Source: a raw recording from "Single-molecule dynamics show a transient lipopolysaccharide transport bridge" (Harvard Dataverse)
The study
The authors film single dye-labelled subunits of the machine (LptA, B, C, D or E) in bacteria, inferred to be live Escherichia coli. By general knowledge, these proteins carry LPS from the inner to the outer membrane. Some recordings are for tracking (0.1 s per frame), others for spot lifetimes.

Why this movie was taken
It is one of many recordings comparing labelled LptC with and without arabinose-induced extra wild-type LptC; this is an uninduced control, without arabinose. Grey: LptC, the inner-membrane-anchored subunit (tag and exact dye unknown). Single panel, TIRF, so only the cell side next to the coverslip is lit; cell outlines are not shown. 150 frames, 0.10 s apart, 0 to 15.2 s, the start of a 41 s recording. No stimulus during the movie. A spot-rich 30.7 µm crop, enlarged 2x to 0.080 µm per pixel, lightly smoothed, static background subtracted, fixed contrast with the brightest objects saturated; no bleach or drift correction. Spots can vanish by bleaching, blinking or leaving the lit zone; some may be dye on the glass. Brightness and spot counts cannot be compared between movies.

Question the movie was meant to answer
How do individual labelled LptC molecules behave over time, moving or staying in place, when extra LptC is not induced?

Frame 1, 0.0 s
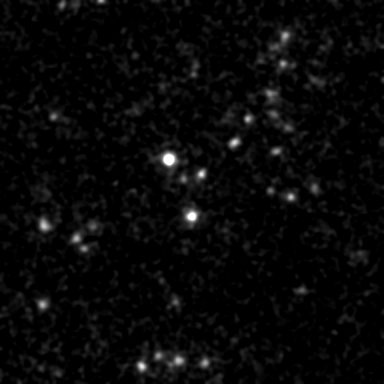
LptC is one link in the machine that carries LPS across the E. coli envelope. In established models, the ATPase LptB powers LptF and LptG, which pull LPS out of the inner membrane. LptC, held there by a single transmembrane helix, passes it to LptA, whose periplasmic bridge reaches LptD/E in the outer membrane. LptC built into a complete bridge should be tethered at both membranes and nearly still, whereas LptC outside a bridge should diffuse along the inner membrane, probably far enough to blur within 0.1 s. Staying put or moving therefore reports on assembly. Without arabinose, no induced wild-type LptC should be competing for places in the machine.

At this starting moment, some two to three dozen labelled LptC candidates are resolved, in loose groups a few micrometres across that plausibly mark individual cells, such as the short row of four near the lower edge. Many are compact, as slow or held molecules would be; others are faint and smeared, which could mean motion, a position deeper in the lit zone, or noise. The two brightest spots probably carry several dyes, or are dye on the glass. One frame cannot separate bound from mobile LptC; persistence in place over the next seconds will.

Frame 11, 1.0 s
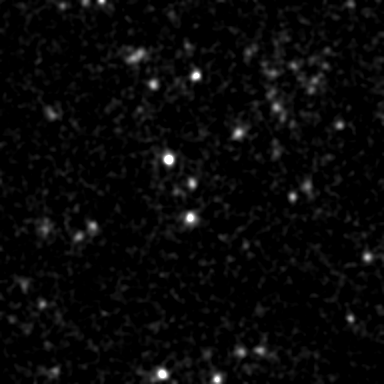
LptC is behaving as a mixed population: some molecules hold station while others move or drop out. Near the left side, two isolated molecules stay within a few tenths of a micrometre for the whole second, as expected for LptC held in a bridge, though one second also fits slow diffusion. By contrast, the compact row near the lower edge reshuffles within tenths of a second, so compactness in one frame was a poor sign of tethering. Most of the upper-right group also keeps rearranging as faint smears, probably free LptC wandering in the inner membrane, although crowding prevents matching molecules between frames. Not all of it is mobile: at least two faint sites in that group keep their places to within about 0.1 to 0.2 µm from 0.3 s on.

A molecule above the brightest spot sharpens by 0.2 s and is then seen repeatedly at nearly the same place, as is one near the right edge that began diffuse. Capture into a machine could explain this, but so could blinking or a change in depth. The two brightest spots barely move, which still fits either held clusters or dye on the glass.

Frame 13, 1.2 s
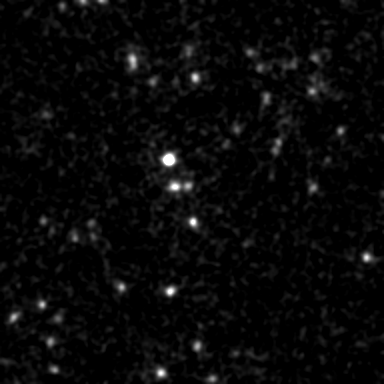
LptC still divides into held and moving molecules, and entry into and loss from view are fast. The molecule near the right edge, one at lower left and the brightest spot stay essentially in place, so drift cannot explain motion elsewhere. Below the brightest spot, a bright object shifts about 0.4 µm by 1.1 s, then holds. Such a step is possible for LptC moving in the inner membrane, and it argues against dye fixed to the glass.

Two faint, smeared signals between those objects become a compact pair by 1.2 s. Farther down, a molecule appears faintly at 1.1 s and brightens at the same place. Slowing after joining a bridge is possible, but so are blinking and arrival in the lit zone. A lower-edge molecule disappears at 1.1 s and a dim one returns nearby at 1.2 s, so a brief absence cannot be read as LptC leaving a bridge. Two frames are too few to call any of these captures.

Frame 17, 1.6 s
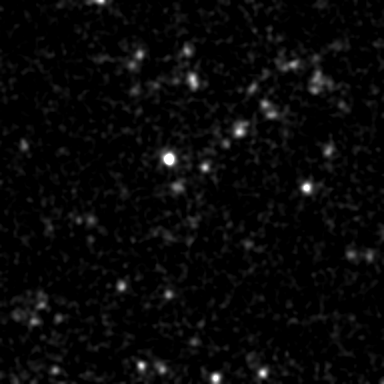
LptC molecules keep switching between moving and holding, and one of the two brightest objects has now gone dark. That object, below the brightest spot, drops to about a third of its peak at 1.3 s, partly recovers by 1.5 s and is no longer distinct at 1.6 s, having crept about 0.7 µm since 0.9 s. The steep fall and recovery favour a few blinking or bleaching dyes, and the creep is unlike dye fixed to the glass.

Near the centre, two LptC sites about 1.5 µm apart stay put while their brightness rises and falls, as tethered molecules with flickering dyes would. At right, one molecule slides about 0.6 µm, smears at 1.4 s, then is compact and bright by 1.6 s. That looks like diffusion followed by arrest, possibly capture by LptB2FG or a bridge, but the arrest is only a frame or two old.

At lower left, one molecule fades by 1.4 s and returns at the same place, favouring blinking over departure. Of the pair below the brightest spot, the partner is lost by 1.5 s and the brighter member dims sharply by 1.6 s without travelling, consistent with bleaching though release is not excluded. Some lower-edge molecules now persist; the upper-right group still rearranges.

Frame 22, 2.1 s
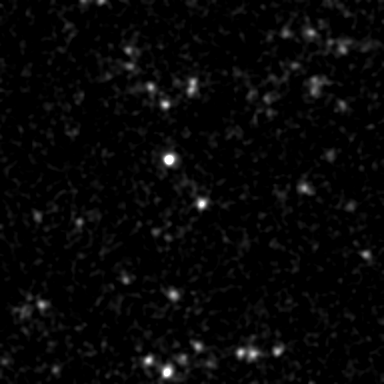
LptC still splits into held, slowly wandering and lost molecules, and the arrest suspected at right has now lasted about half a second. That molecule dims and broadens slightly but stays within a few tenths of a micrometre, which strengthens the case for tethering in the transport machine without proving it. At upper left, another turns on around 1.7 s and holds through 2.1 s, consistent with capture or a dye recovering on LptC already held.

Near the brightest spot, a bright signal seems to leap more than 2 µm per frame between 1.8 and 2.0 s. Membrane diffusion should not be that fast, and dimmer signals remain at the sites it "left", so separate molecules are probably brightening in turn. Both earlier sites are dark by 2.1 s, through bleaching, blinking or departure.

Two neighbours above the brightest spot stay together while their arrangement shifts slightly, suggesting confined or slow LptC. Below centre, one molecule creeps about 0.6 µm, so slow need not mean tethered.

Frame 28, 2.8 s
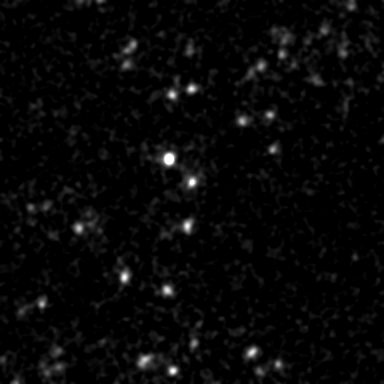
LptC continues to divide into held, slowly wandering and fast or lost molecules, and the suspected arrest at right has ended. That molecule stays put as it dims through 2.3 s and is gone by 2.4 s. Loss without travel favours bleaching or a dark dye, but fast release is not excluded, so about 0.7 s is only a minimum hold.

The best-followed molecule, at lower left of centre, stays in view while flickering but is not fixed: it creeps about 0.5 µm in this interval and is about 1 µm from its 1.6 s position by 2.6 s. Slow movement of this kind fits LptC in a complex that itself diffuses, or a loosely confined molecule, better than a rigid tether. Slow motion is plain elsewhere too: LptC above the brightest spot moves roughly 0.8 µm toward the pair, whose upper member fades by 2.7 s while the lower stays. Below the brightest spot, one molecule creeps and disappears as two others brighten, so the changed pattern is not one molecule jumping.

Faint, clumped LptC right of centre reshuffles, then resolves into three separate spots at 2.8 s. One has kept its place since 2.6 s; whether it was captured or is pausing is unresolved.

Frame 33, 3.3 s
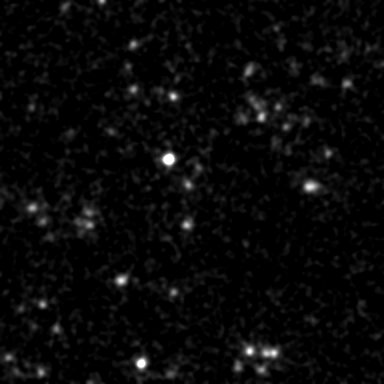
LptC keeps sorting into persistent, slowly moving and briefly visible molecules, and the possible capture right of centre did not last. That trio is faint by 2.9 s and has lost its distinct spots by 3.1 s, then shifting, smeared signals occupy the area. The molecule in place since 2.6 s was therefore at most a short hold, through pausing, release or bleaching.

Long holds continue elsewhere. The tethering candidate at lower left of centre stays within about 0.4 µm. Above the brightest spot, the left partner is dark at 3.0 s and back at its old site by 3.1 s; the lower central site is lost for several tenths of a second, then also returns in place. Such returns favour blinking of held LptC, although replacement by another molecule is possible.

At the lower edge, one LptC sharpens and holds from 3.0 s. At right, another appears at 3.1 s and brightens nearly in place: both are candidate arrests, but still brief.

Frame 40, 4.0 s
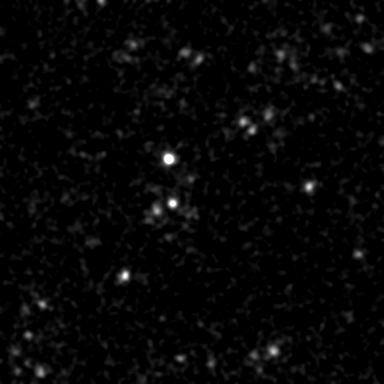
LptC shows its range of mobility clearly in this interval. The candidate arrest at right has strengthened: it stays within about 0.3 µm throughout, so it has now held for roughly 0.9 s, and only dims at 4.0 s. Free diffusion should have carried it off; tethering in the transport machine fits, though dye stuck to the glass would look the same. In contrast, the molecule below centre moves about 1.4 µm away from the brightest spot by 3.8 s, in modest steps, then is lost: slow movement in the inner membrane, without evidence of active transport.

The lower-edge candidate holds only until 3.5 s. The spot seen 2 µm away at 3.7 s is probably a neighbour already present at 3.4 s, not the same molecule leaping. The remaining partner above the brightest spot also stays put until it fades, consistent with bleaching or release.

Below the brightest spot, one LptC resolves at 3.8 s and sharpens in place by 4.0 s, a new but brief capture candidate. The long-held molecule at lower left of centre dims, recovers and shifts about 0.4 µm, so its tether may itself move slowly.

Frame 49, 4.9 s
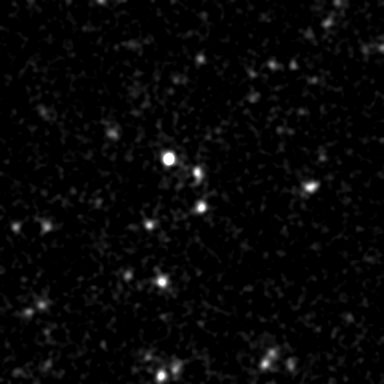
Some labelled LptC stays held while shorter holds start and end around it. The candidate at right has now kept its place for about 1.8 s with a scatter of only some 0.05 µm, ending slightly elongated, from a small movement or a neighbour. Free membrane diffusion should have carried it away, so it is fixed by something: a tether in the transport machine would do it, but so would adhesion of dye to the glass, and a single site cannot prove a complete bridge.

The long-held LptC at lower left of centre dims sharply by 4.3 s, before a bright one appears about 3 µm away at 4.5 s. This is probably not a leap: a weak signal is seen again near the old site at 4.7 and 4.9 s. The newcomer holds for two or three tenths of a second, then shifts about 0.5 µm, so it may be only slowly mobile.

The capture candidate below the brightest spot fades nearly in place and is lost by 4.5 s, through bleaching, blinking or release. Beside it, another LptC keeps its place from 4.3 s while flickering, now the better capture candidate.

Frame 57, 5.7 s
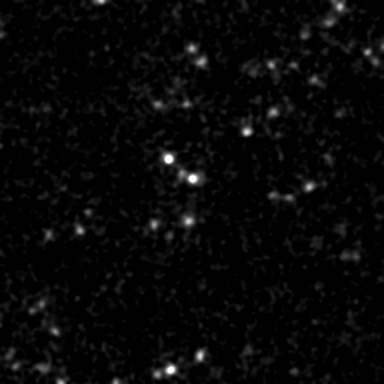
Labelled LptC shows both sides of the tethered-versus-mobile balance, with one hold now clearly long and another ending in possible release. The candidate at right stays at the same site, so it has held for about 2.6 s. It is compact again, suggesting that its elongation at 4.9 s was a passing neighbour or a slight wobble. A stable tether in the transport machine fits, with dye fixed to the glass as the alternative that stillness alone cannot exclude.

LptC just below the brightest spot shifts about 0.5 µm by 5.2 s, then stays put through 5.7 s, a slow-then-held sequence compatible with capture. The molecule beneath it holds until 5.3 s, then smears and dims. A signal sharpens about 1.5 µm away by 5.7 s, so release into the membrane is possible, but the gap is too faint to exclude bleaching and a different molecule.

The newcomer at lower left of centre wanders within about 0.7 µm and is gone by 5.6 s without travelling away, favouring bleaching or a dark dye. Above it, another LptC flickers nearly in place throughout.

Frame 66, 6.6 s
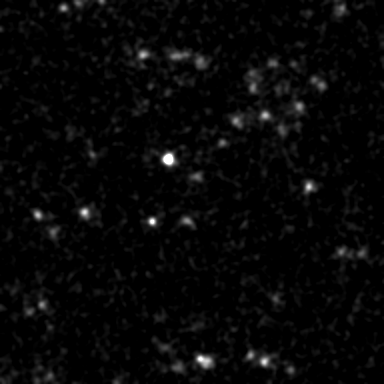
LptC continues to show long holds, short holds and wandering side by side. The candidate at right has kept its site for about 3.5 s without interruption. It is as still as a fixed object, which fits a stable tether in the transport machine or dye on the glass. Another molecule, below and left of the brightest spot, also stays within a few tenths of a micrometre throughout.

A shorter hold is seen at lower right: one LptC is clear by 6.0 s, stays within about 0.4 µm through 6.5 s, then fades nearly in place. This could be brief capture, but bleaching would end the signal the same way. At far left, another has held since about 6.0 s.

The capture candidate just below the brightest spot weakens: it dims, recovers, smears by 6.1 s and is only faint afterward, through motion or dye loss. Up and to the right of the brightest spot, two LptC molecules dim or blur by 6.3 s, and several separate signals then appear. These are probably mobile LptC, although individuals cannot be matched.

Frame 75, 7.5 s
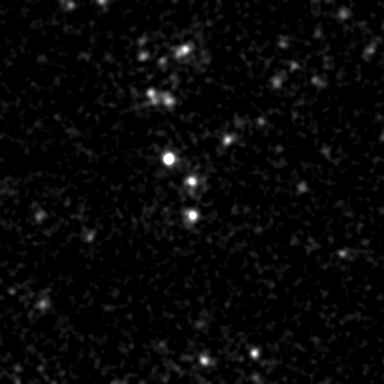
The long hold at right ends in this interval, while other LptC flickers at its site and new holds begin nearby. The candidate at right dims and is dark by 6.9 s, after about 3.8 s in place. A weak signal is back at exactly the old site at 7.1 s, which favours a dark dye over departure. From 7.2 to 7.5 s, however, the weak signals lie 0.5 to 0.7 µm away, more than ten times the scatter of the hold itself. They are therefore another, mobile LptC or a molecule just released, and do not extend the hold. LptC just up and right of the brightest spot holds through 7.1 s, disappears, then returns in place at 7.5 s.

Above the brightest spot, one molecule seems to jump about 1.8 µm after 6.7 s, then holds through 7.5 s. A second signal near the first site from 7.3 s makes two molecules likelier than fast travel followed by capture.

The persistent molecule below and left of the brightest spot fades in place by 7.2 s, consistent with bleaching. Below the brightest spot, two smeared signals sharpen at 7.5 s, perhaps slowing on capture, but it is too early to tell.

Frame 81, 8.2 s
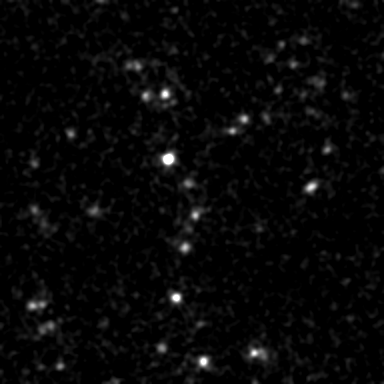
LptC keeps exchanging between short holds and motion, and the two molecules that sharpened below the brightest spot now part ways. The lower stays within about 0.3 µm through 8.2 s, making capture plausible, although neighbours flicker beside it. The upper dims in place after 7.7 s and is only faint at 8.2 s, so its hold was brief or its dye is failing. Two lower-edge molecules also keep their sites throughout, as tethered LptC should.

Up and right of the brightest spot, one LptC holds faintly until 7.9 s. By 8.0 s only smears remain there, and two compact signals form about 1 to 2.5 µm away by 8.2 s. Release into the inner membrane fits this, but so does bleaching plus new arrivals.

At right, a faint, displaced signal is lost, and from about 7.9 s a molecule brightens within about 0.2 µm of the site that held so long earlier. Return to the same spot fits a dye recovering on fixed LptC, a machine accepting another LptC, or dye on the glass; it does not fit a chance pause by a wanderer. Below centre, another LptC brightens at 8.1 s, too recent to call captured.

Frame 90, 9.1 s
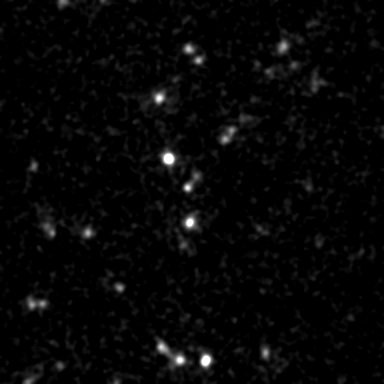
Labelled LptC again shows slow movers, holds and fast losses, with the clearest new candidate holds along the lower edge and up and right of the brightest spot. At the latter site, one LptC lit since 8.0 s is present in every frame and scatters only about 0.04 µm, so it is fixed rather than slow. Along the lower edge, one molecule stays within about 0.4 µm throughout. A neighbour appears about 2 µm away at 8.6 s and keeps its site through 9.1 s, so it is a half-second capture candidate. A third, lost after 8.2 s, is back at its old site by 9.0 s, which favours blinking of held LptC.

Well below the brightest spot, LptC brightens sharply by 8.4 s, then creeps only about 0.4 µm through 9.1 s. It may ride a slowly moving tether; the flare probably reflects overlapping dyes or a change in depth. The molecule that brightened below centre at 8.1 s is gone by 8.4 s, so capture there is unsupported.

At lower right, three LptC spots briefly line up, then smear and fade by 9.0 s, consistent with mobile molecules in one cell, though bleaching could contribute. The molecule holding at right since 7.9 s dims, but faint signals recur near its site.

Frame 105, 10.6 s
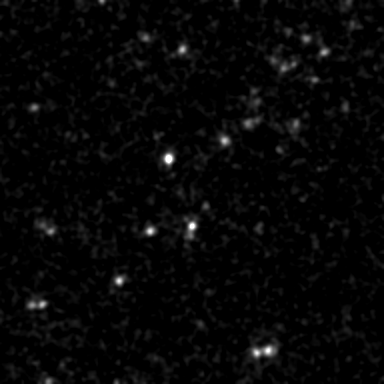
LptC again shows arrivals, holds and losses, and two new arrivals now hold for a second or more. Well to the left of the bright, slowly shifting LptC below the brightest spot, one molecule appears by 9.4 s and stays within about 0.1 µm through 10.6 s. Right of the brightest spot, another holds within about 0.3 µm from 9.6 s after only smears nearby. Both fit capture into the transport machine, though dye recovery on held LptC, or dye landing on the glass, could look the same.

The lower-edge candidates do not last: all three are lost in place by 9.6 s. Such clustered loss could be independent bleaching, or that part of a cell leaving the lit zone, so it is poor evidence for release.

Up and right of the brightest spot, LptC occupies two sites about 0.8 µm apart. One, already held at 8.0 s, stays lit and fixed until about 10.3 s, a hold of some 2.4 s that ends without travel. The other brightens and fades within about 0.4 µm, favouring blinking of a confined molecule. At lower right, signals recur within a small region, so the earlier fading there need not mean LptC diffused away.

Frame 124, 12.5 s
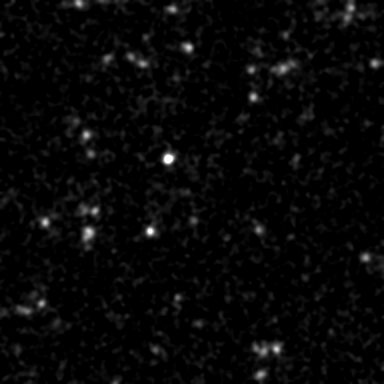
LptC held in place is now easier to tell from LptC that creeps. The molecule well to the left of the slowly shifting LptC below the brightest spot stays within about 0.1 µm through 12.5 s. It has held about 3 s, so it is tethered or stuck rather than slowed. The slowly shifting molecule itself, in view for almost 5 s, dims at 12.1 s and is lost by 12.3 s, with only a weak return near its site by 12.5 s. Loss in place favours bleaching or a dark dye. At lower left, the right-hand member of a pair also keeps its site. It has done so in every frame since the start, scattering only about 0.04 µm, which suits dye on the glass at least as well as LptC in a bridge.

The candidate right of the brightest spot fades nearly in place by about 11 s and does not return. Nearer the brightest spot, up and to its right, LptC returns at 11.3 s, and signal then alternates between two sites about 1 µm apart, more like blinking at separate sites than travel.

Along the lower edge, one LptC apparently moves about 2 µm between 10.9 and 11.6 s, stays put through 11.9 s, then fades. Diffusion followed by brief capture fits, though identity is uncertain. Below the brightest spot, another holds within about 0.5 µm from 11.2 to 12.2 s, then vanishes.

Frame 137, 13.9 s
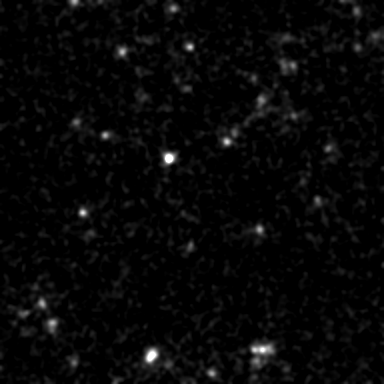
LptC ends one long hold and keeps another, while new arrests build on the left. The molecule well to the left below the brightest spot stays on site through 13.8 s, then is gone in a single frame by 13.9 s, a hold of about 4.5 s. The abrupt loss with no departure track is what one bleaching dye would give, though fast release is not excluded. At far left, a bright LptC that had held within about 0.2 µm since about 12.3 s is likewise lost between 13.6 and 13.7 s. The bright, slowly shifting molecule does not come back; a dimmer LptC about 1.5 µm beyond its old site flickers from about 13.4 s. LptC right of centre holds throughout, within about 0.1 µm. The right-hand member of the lower-left pair also keeps its site, but since it has never left it, it says little about capture.

Left of the brightest spot, LptC sits about 1.5 µm from an earlier site by 13.0 s, then stays within about 0.4 µm through 13.9 s. Diffusion followed by capture fits, but the 12.8 s signal does not link the sites clearly. A lower-edge molecule holds from 13.3 s and flares at 13.9 s, perhaps from a second overlapping dye. Right of the brightest spot, faint streaks suggest mobile LptC.

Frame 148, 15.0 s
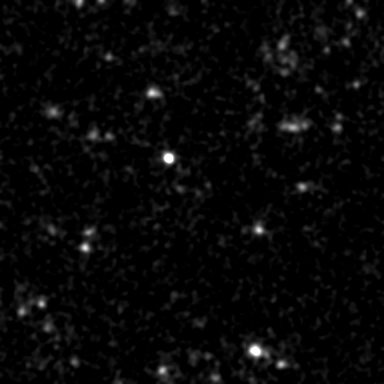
LptC still ranges from seconds-long holds to brief stops and motion. LptC right of centre has strengthened: faintly seen from about 11.3 s and clear from 11.7 s, it has now stayed put for over 3 s within about 0.1 µm. Free membrane diffusion should have carried it away, so it is tethered, perhaps in the transport machine, or stuck to the glass. The right-hand member of the lower-left pair is just as still, but it has been lit since the first frame. A single dye that never bleaches in 15 s would be unusual beside its neighbours, so several dyes or a glass-bound object is the safer reading.

Right of the brightest spot, one molecule holds within about 0.4 µm until it fades at 14.8 s. A neighbour sharpens at 14.3 s, holds half a second, and is lost by 15.0 s. Nearby, two signals become a smear over 2 µm long, from mobile LptC or several overlapping molecules.

The capture candidate left of the brightest spot weakens, having left its site by 14.1 s. Well below the brightest spot, LptC already faint at 13.9 s flares at about 14.0 to 14.1 s and vanishes after 14.5 s, consistent with blinking or bleaching. The brightest spot's immobility throughout increasingly suggests an aggregate or glass-bound dye.

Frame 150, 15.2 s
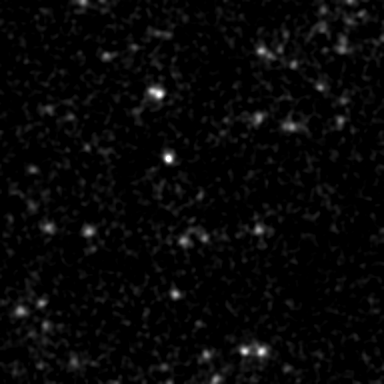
Labelled LptC ends the clip as it began, with held molecules beside others that move or drop out. The molecule right of centre keeps its site through 15.2 s, a hold of about 3.5 s, so a tether, possibly in the transport machine, still fits. The right-hand member of the lower-left pair also stays, but having been lit and immobile for the whole clip, like the brightest spot, it may be dye on the glass.

At the lower edge, one very bright signal stretches and dims at 15.1 s, then resolves into two about 1.4 µm apart. Two LptC molecules that overlapped and then diffused apart would explain this, though separate blinking neighbours could too. The two LptC molecules left of centre trade brightness at fixed sites, so this is flicker rather than one molecule moving. Below centre, another brightens in place over two frames, too briefly to call capture.

Without induced LptC, some labelled molecules therefore stay put for seconds while others creep or move. Because most holds end without a departure track, they give minimum times and do not measure release.

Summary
In established models, LptB2FG uses ATP to extract LPS from the inner membrane. LptC, whose one transmembrane helix sits between LptF and LptG [PMC9972910], receives it and passes it to LptA, whose bridge leads to LptD/E in the outer membrane. LptC in a bridge should be nearly still, as TolA becomes when a colicin links it to the outer membrane [PMC5852019]; free LptC should diffuse.

Over 15.2 s, labelled LptC behaved as a mixture. Some signals were pinned, scattering only 0.03 to 0.05 µm: one at right from 3.1 to 6.8 s, one up and right of the brightest spot from 8.0 to 10.3 s, one to the left and below the brightest spot from 9.3 to 13.8 s, and one right of centre from 11.7 s to the end. Others stayed in view but crept, such as the flickering molecule at lower left of centre, which moved about 1 µm between 1.6 and 2.6 s. Others moved further, such as one that wandered about 1.4 µm by 3.8 s, or formed shifting smears at upper right. Many holds lasted under a second. Most signals vanished without a departure track, so bleaching, blinking and release stayed mixed. The overall pattern did not visibly change.

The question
Partly answered. Without induced LptC, some labelled molecules stay in place for seconds, as expected if tethered in the transport machine, while others creep or appear as smears. The holds are best shown at 3.1–6.8 s (right) and 9.3–13.8 s (left and below the brightest spot); slow motion is clearest at 3.3–4.0 s. Move-then-hold sequences (1.6–2.1 s, 5.2–5.7 s) suggest capture but are short.

Stillness alone does not establish a tether. In two companion uninduced recordings with cell outlines, 11 of 34 signals pinned for two seconds or more lay over 0.4 µm from any cell, about what random placement would give, so dye on the glass can mimic held LptC. The movie gives no bound fractions or release rates: crowding breaks tracks, and bleaching ends them. Nor can it show a complete bridge, or whether extra LptC changes behaviour; that needs the arabinose recordings.

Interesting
1. Two kinds of fixed site appear. The lower-left site is lit in every frame and is nearly as still as the brightest spot, so several dyes or dye on the glass is likely. The right site goes dark after 6.8 s and lights again within about 0.2 µm at 7.9 s: a blinking LptC, a machine that accepts another LptC, or glass-bound dye. I am confident of the persistence and recurrence, not of their cause. Two-colour imaging with LptB or LptD, cell outlines and dye-only controls would separate these.

2. Some persistent molecules creep. The bright LptC below the brightest spot, in view from about 7.4 to 12.2 s, shifts about 1 µm between 7.5 and 10.2 s. It may be held in a complex that diffuses slowly, perhaps LptB2FG without an outer-membrane partner. Confidence is low, since several molecules may overlap. Tracking it after LptA depletion, with drift markers, would test this.

3. Bright LptC pairs appear at the lower edge, about 1 µm apart at 10.6 s and 1.4 µm at 15.2 s, the latter after an apparent split. Neighbouring machines or chance overlap could explain them. Confidence is low; sparser labelling and spacing compared with randomised positions would help.

